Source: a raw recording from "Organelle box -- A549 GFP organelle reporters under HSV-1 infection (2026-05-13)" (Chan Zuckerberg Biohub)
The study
Live A549 human lung adenocarcinoma cells, each well carrying one of eight GFP-tagged organelle markers, were filmed uninfected or with mCherry-tagged herpes simplex virus 1 (HSV-1) at MOI 3. The collection lets organelle markers be compared over time with and without infection. For this marker there are 15 infected fields (well C3) and 9 uninfected fields (well D3).

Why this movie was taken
It is one uninfected control field, well D3; no virus was added. Top left: GFP-COG8, a Golgi apparatus marker, as a maximum projection that may not span the whole cell depth. Top right: label-free phase, one plane. Bottom left: the virus's mCherry channel, one plane. Bottom right: Hoechst (DNA), one plane. Spinning-disk confocal, 0.352 µm per pixel, 8 frames at 0, 3, 6, 9, 12, 15, 18 and 21 h after virus was added to the infected wells. Cells can move, divide or detach unseen between frames. Contrast is fixed, with gamma 0.7 on fluorescence; the brightest parts can saturate. Bleaching, drift and focus are uncorrected. Fields of one well may overlap and are not independent replicates. The field was not chosen for what it shows.

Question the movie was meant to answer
Without infection, do the COG8 signal, the cells and their nuclei change over 21 h, and if so how, as a baseline for the infected fields?

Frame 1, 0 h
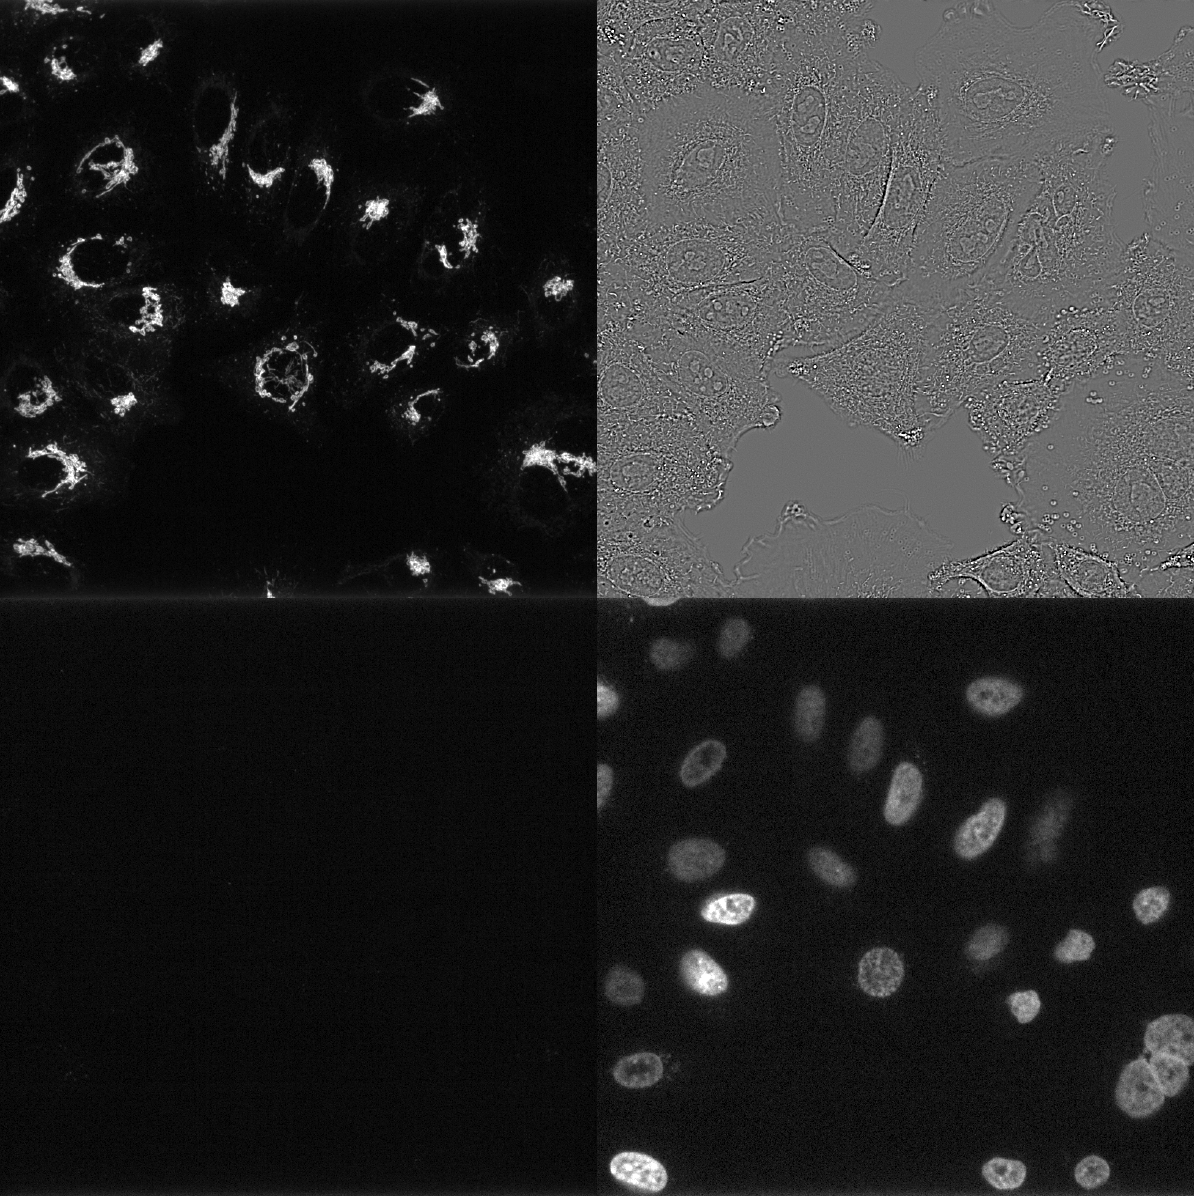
These A549 lung epithelial cells carry GFP-COG8, a subunit of the conserved oligomeric Golgi complex. From other work, COG tethers vesicles that recycle glycosylation enzymes between cisternae, and microtubules and dynein gather Golgi stacks into a ribbon beside the nucleus. HSV-1 is known to disperse the Golgi in many cell types; this uninfected field shows how far Golgi shape, nuclei and cell number change without virus.

At the start, the cells are spread and attached in a subconfluent sheet, with thin margins bordering an open gap. The mCherry channel shows no cell signal, as expected without virus. Most cells hold COG8 in a compact juxtanuclear cap or crescent, so their ribbons look assembled, though compactness already varies from cell to cell.

One cell instead has COG8 in a broken ring around a round nucleus with coarsely granular DNA. It may be approaching mitosis, when chromatin condenses and the ribbon unlinks, but one frame cannot prove this. Two small neighbouring nuclei are possibly recent daughters. Three large, touching nuclei beside an extensive Golgi at the field edge suggest a multinucleate cell, or crowded neighbours. Most other nuclei are smooth ovals in interphase; their uneven Hoechst brightness mixes dye uptake, DNA content and single-plane focus.

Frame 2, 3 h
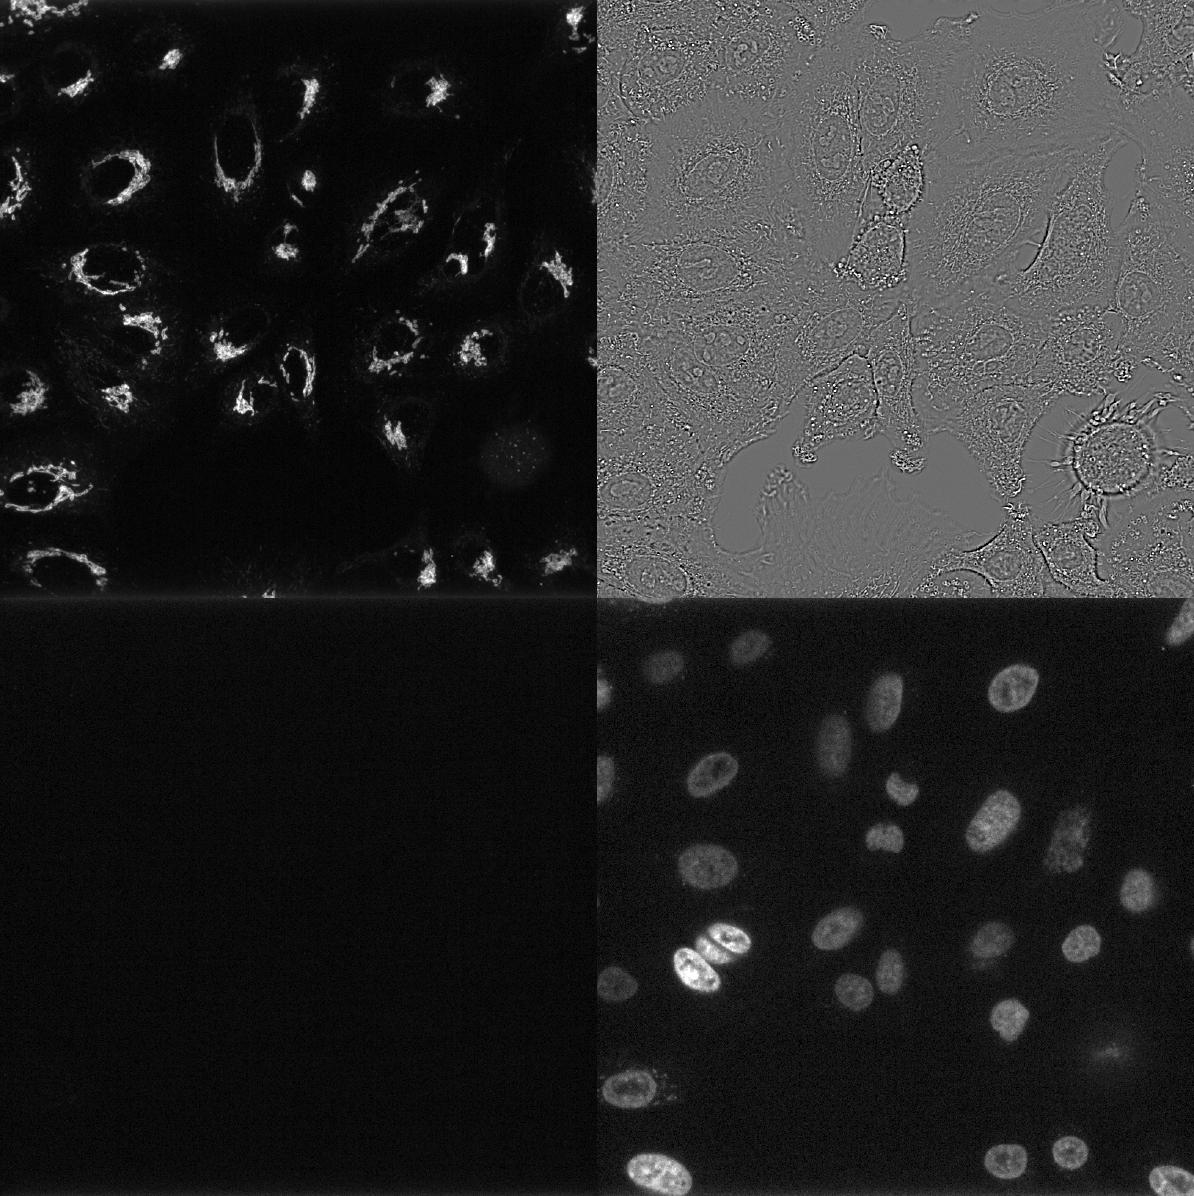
The uninfected cells are cycling, and their Golgi comes apart and reforms as they divide. The cell with the ringed COG8 and granular DNA is replaced by two smaller interphase nuclei, each with its own Golgi, supporting the earlier suggestion that it was approaching mitosis. Nearby, another nucleus has given way to two small, notched nuclei in rounded neighbouring cells. Their notches face away from each other and hold compact COG8 patches, as expected in late telophase or early G1, when Golgi pieces regather around the centrosome.

A third cell has rounded up on retraction fibres. Its COG8 is a dim haze with specks and its Hoechst a faint, blurred bar, fitting a metaphase plate outside the focal plane. The three touching nuclei have vanished from this area, so this may be that cell in mitosis. Other cells keep juxtanuclear ribbons, so Golgi dispersal here follows the cell cycle, without virus.

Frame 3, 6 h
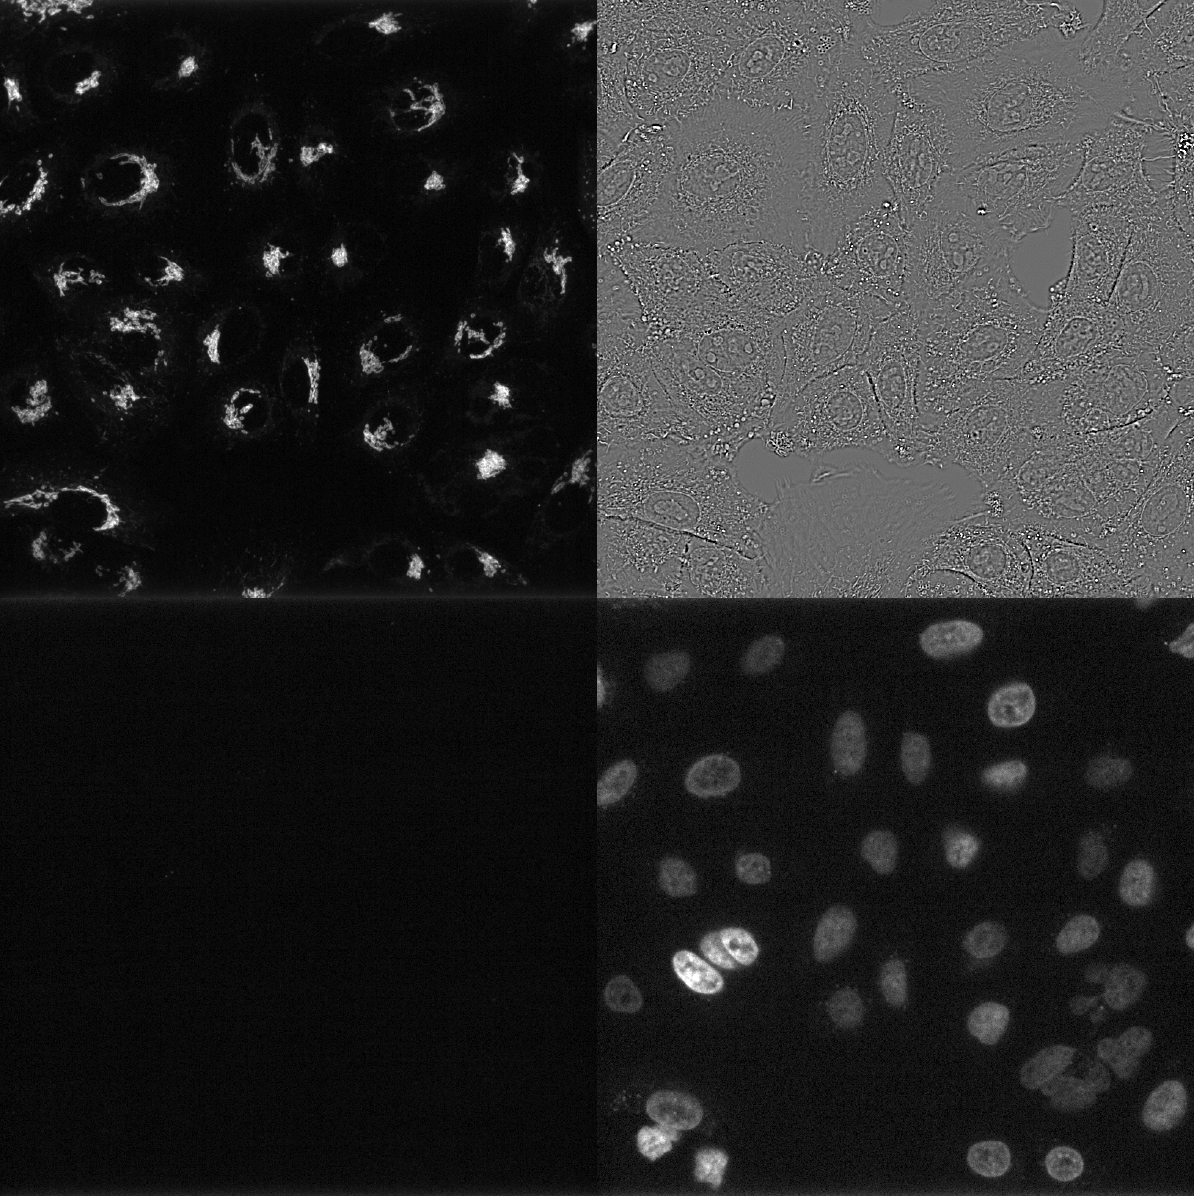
The uninfected cells keep dividing, and each daughter Golgi gathers again within the 3 h interval. The rounded cell has flattened, leaving two clusters of lobed or fragmented nuclei, each beside one compact COG8 patch, with a boundary running between the clusters in phase. It therefore seems to have split into two cells. This supports the mitosis reading and suggests faulty chromosome segregation, probably in an already multinucleate or polyploid cell. Its Golgi nevertheless reassembled, so recovery did not require a normal nucleus.

Elsewhere, several larger nuclei that had extended or ring-like COG8 are each replaced by two smaller nuclei with separate, mostly compact patches, most clearly beside the bright nuclear pair and at the lower left margin. These are probably divisions completed unseen between frames. The notched daughters appear to have spread and separated, with rounder nuclei, as expected in G1.

The two brightest nuclei, well apart at 0 h, have stayed pressed together since 3 h, with COG8 at opposite ends. Hoechst makes one look double, but phase shows one oval outline around both parts, so it is probably a single creased nucleus. The mCherry channel remains empty. Extended ribbons therefore coexist with tight ones at baseline, and compact patches here partly mark recent division.

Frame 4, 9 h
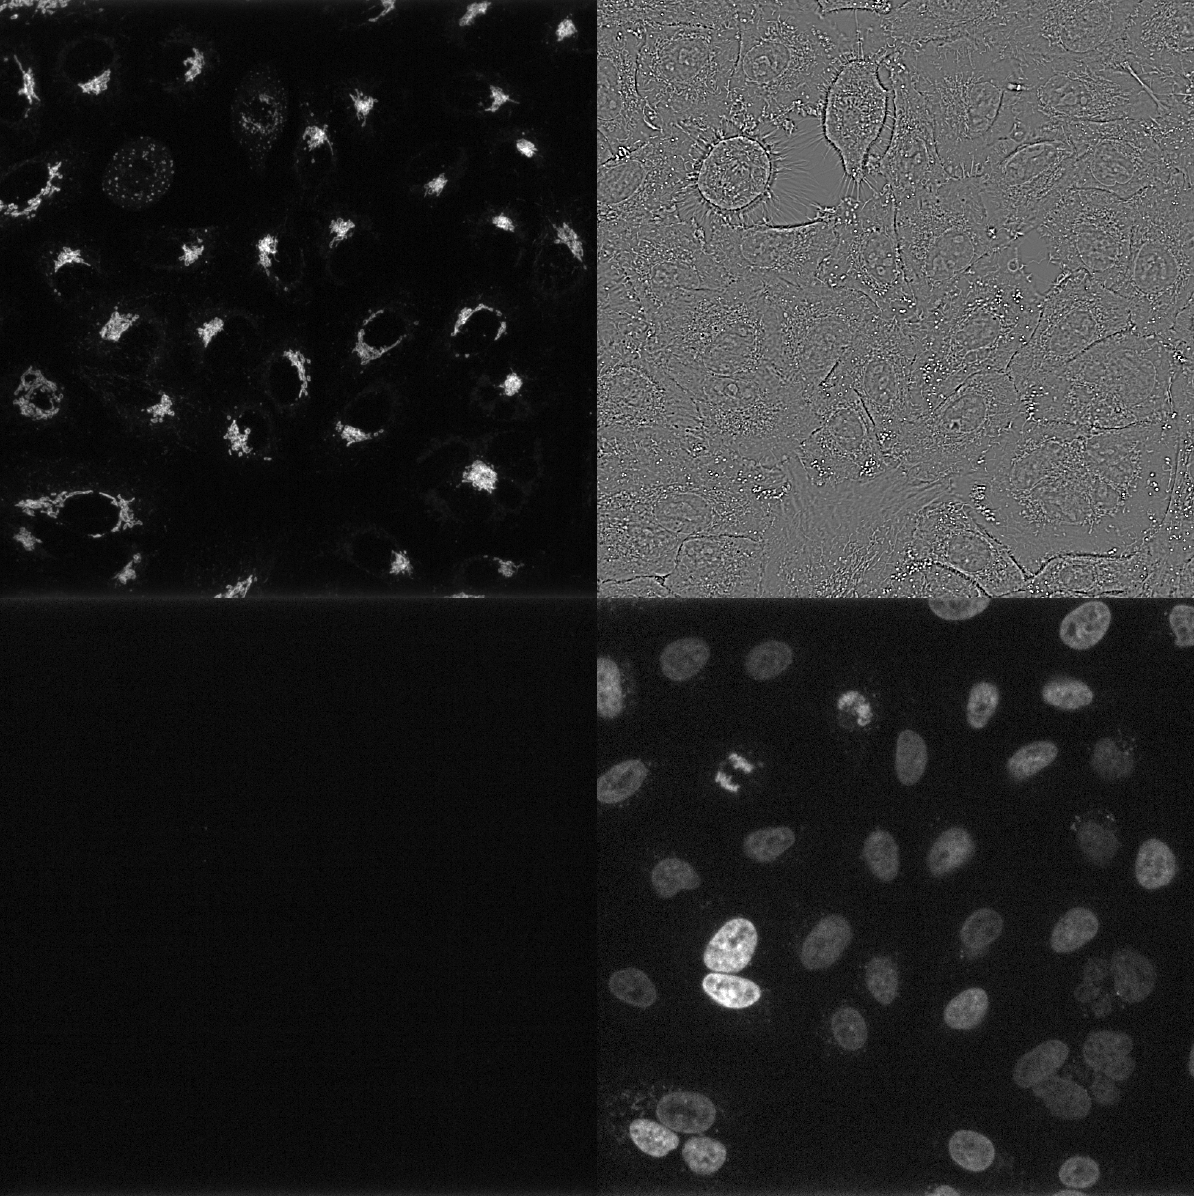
Three cells whose COG8 ringed or partly encircled the nucleus at 6 h have now apparently moved into or through division, supporting an extended Golgi as a frequent prelude to mitosis. One has rounded up on retraction fibres in anaphase, its chromosomes parted into two parallel plates and its COG8 scattered as dim puncta. A neighbour has partly contracted and condensed its DNA into an irregular ring or clumps, probably in prometaphase, with hazy, speckled COG8. The third is replaced by two smaller nuclei with separate compact patches, probably its daughters. In other cells, mitotic kinases unlink and vesiculate the ribbon, so COG8 dimming probably reflects dispersal more than loss.

Other extended ribbons persist, so this shape alone does not predict imminent division. The lobed nuclei remain abnormal beside compact Golgi. The bright pair has shifted so that each nucleus shows one smooth outline, which fits two nuclei throughout, one of them creased or folded earlier.

The sheet has also healed over its open gaps. Bare substrate fell from about a tenth of the field at 0 h to almost none now, and a broad, thin lamella from a cell at the lower edge covered much of the largest gap. Spreading and migration, as well as division, are therefore closing the sheet.

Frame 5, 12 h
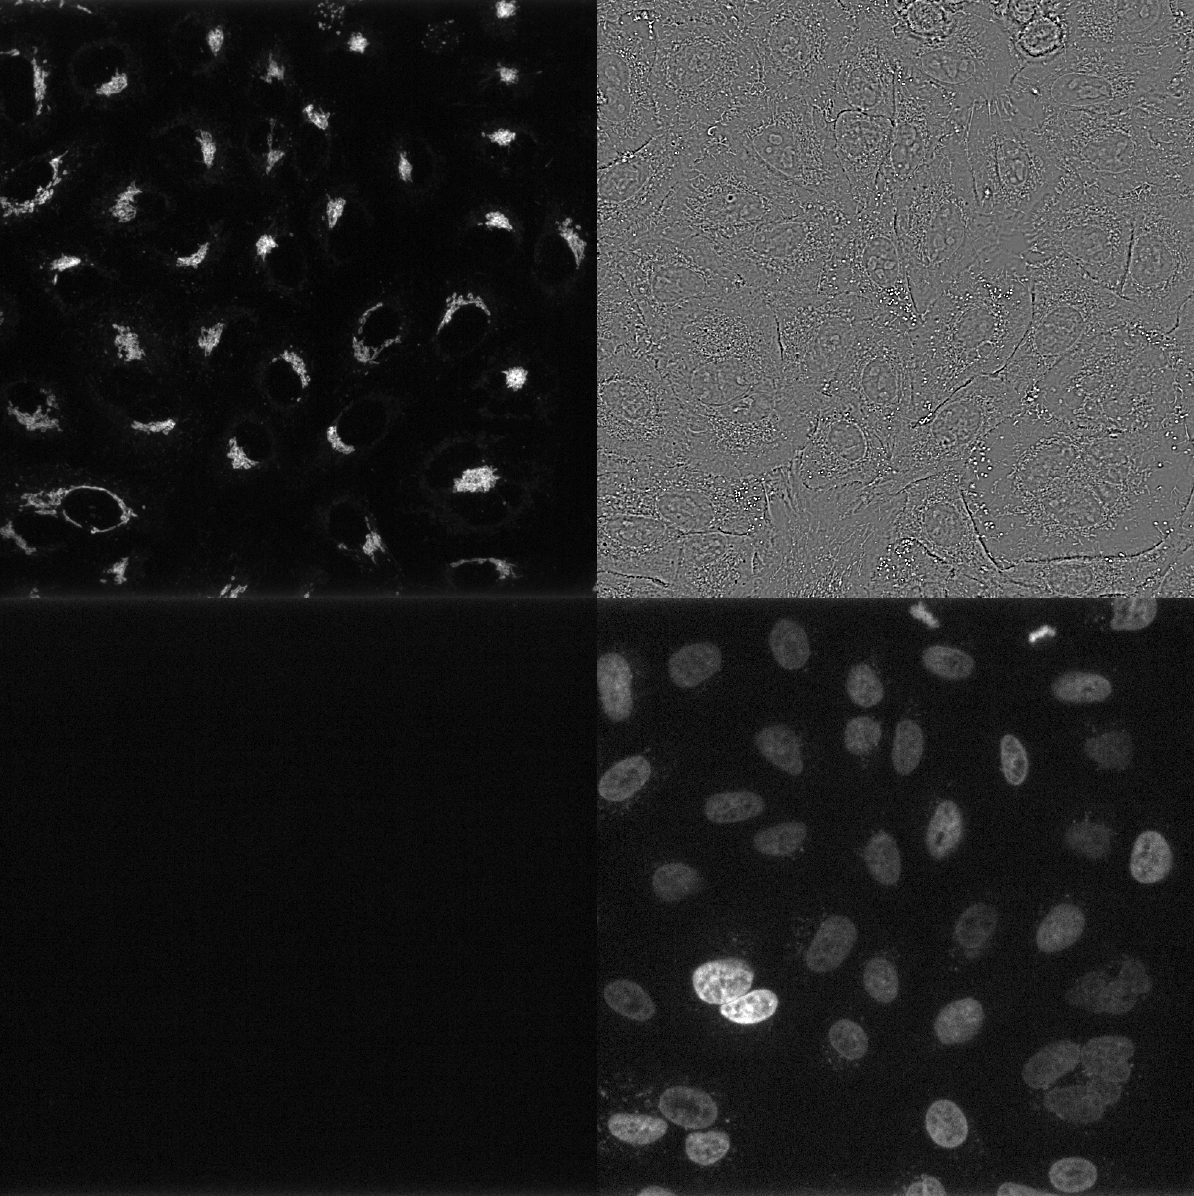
The two cells caught in mitosis at 9 h have apparently finished dividing and rebuilt their Golgi. The anaphase cell is replaced by two separated interphase nuclei and the prometaphase cell by two small, neighbouring ones, each nucleus beside a bright COG8 patch. So the earlier dimming was mainly reversible dispersal. As these cells flattened, the space they had opened by rounding up closed again.

Two other cells have rounded up, with Hoechst bars fitting edge-on metaphase plates. COG8 in both is reduced to specks and haze, with no clear ribbon.

Around one nucleus near the left margin, the COG8 ring has gathered mostly to one side without division, while other extended ribbons persist. Golgi shape therefore also varies within interphase. The lobed nuclei remain misshapen beside compact Golgi.

The two bright nuclei have turned about each other. COG8 patches at opposite ends suggest two adjoining cells rather than one binucleate cell, but no boundary is clear. The mCherry channel remains empty.

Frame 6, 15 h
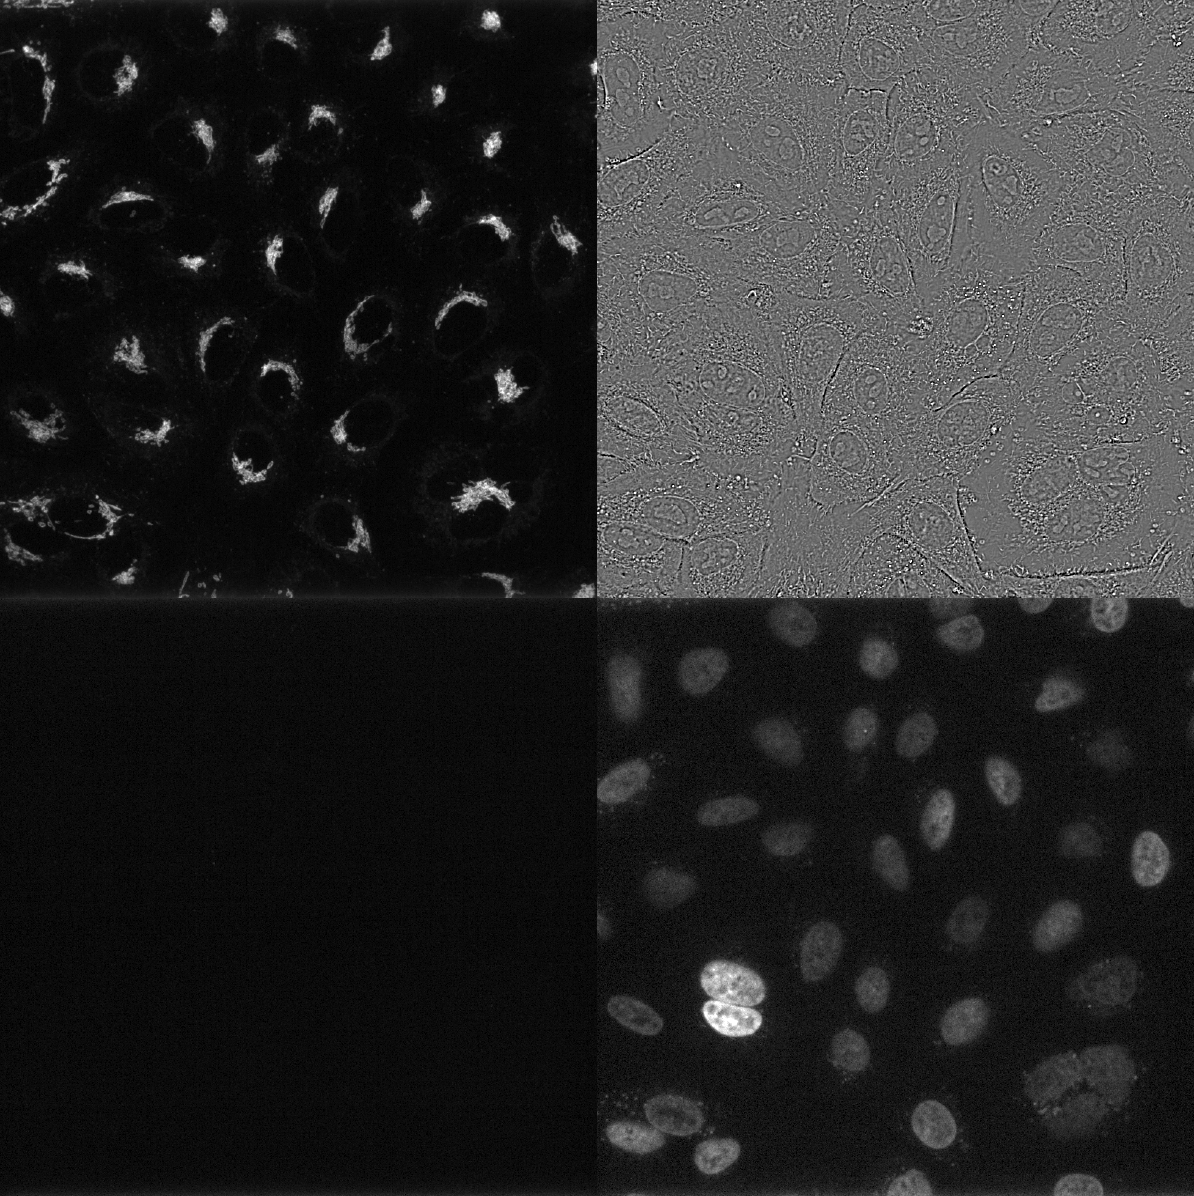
No cell is visibly in mitosis now, and the interphase Golgi becomes the main thing changing. In several cells, COG8 patches that were tight at 12 h have lengthened into crescents along the nucleus, most clearly in the upper left and centre. Some of these cells may be recent daughters, their ribbons probably spreading as they flatten and move through G1, so compactness may be partly a passing post-mitotic state.

The two metaphase cells are no longer rounded. They probably divided, but their area has shifted toward the field edge, where only partial nuclei appear, so neither the daughters nor their Golgi can be identified securely.

Near the lower left corner, a nearly complete COG8 ring has broken into looser pieces around an intact interphase nucleus, again without division. Beside the lower lobed cluster, COG8 has spread into a broader, branched patch, while the nuclei remain misshapen. The two bright nuclei now lie flat against each other, with COG8 still at opposite ends. The mCherry channel stays empty.

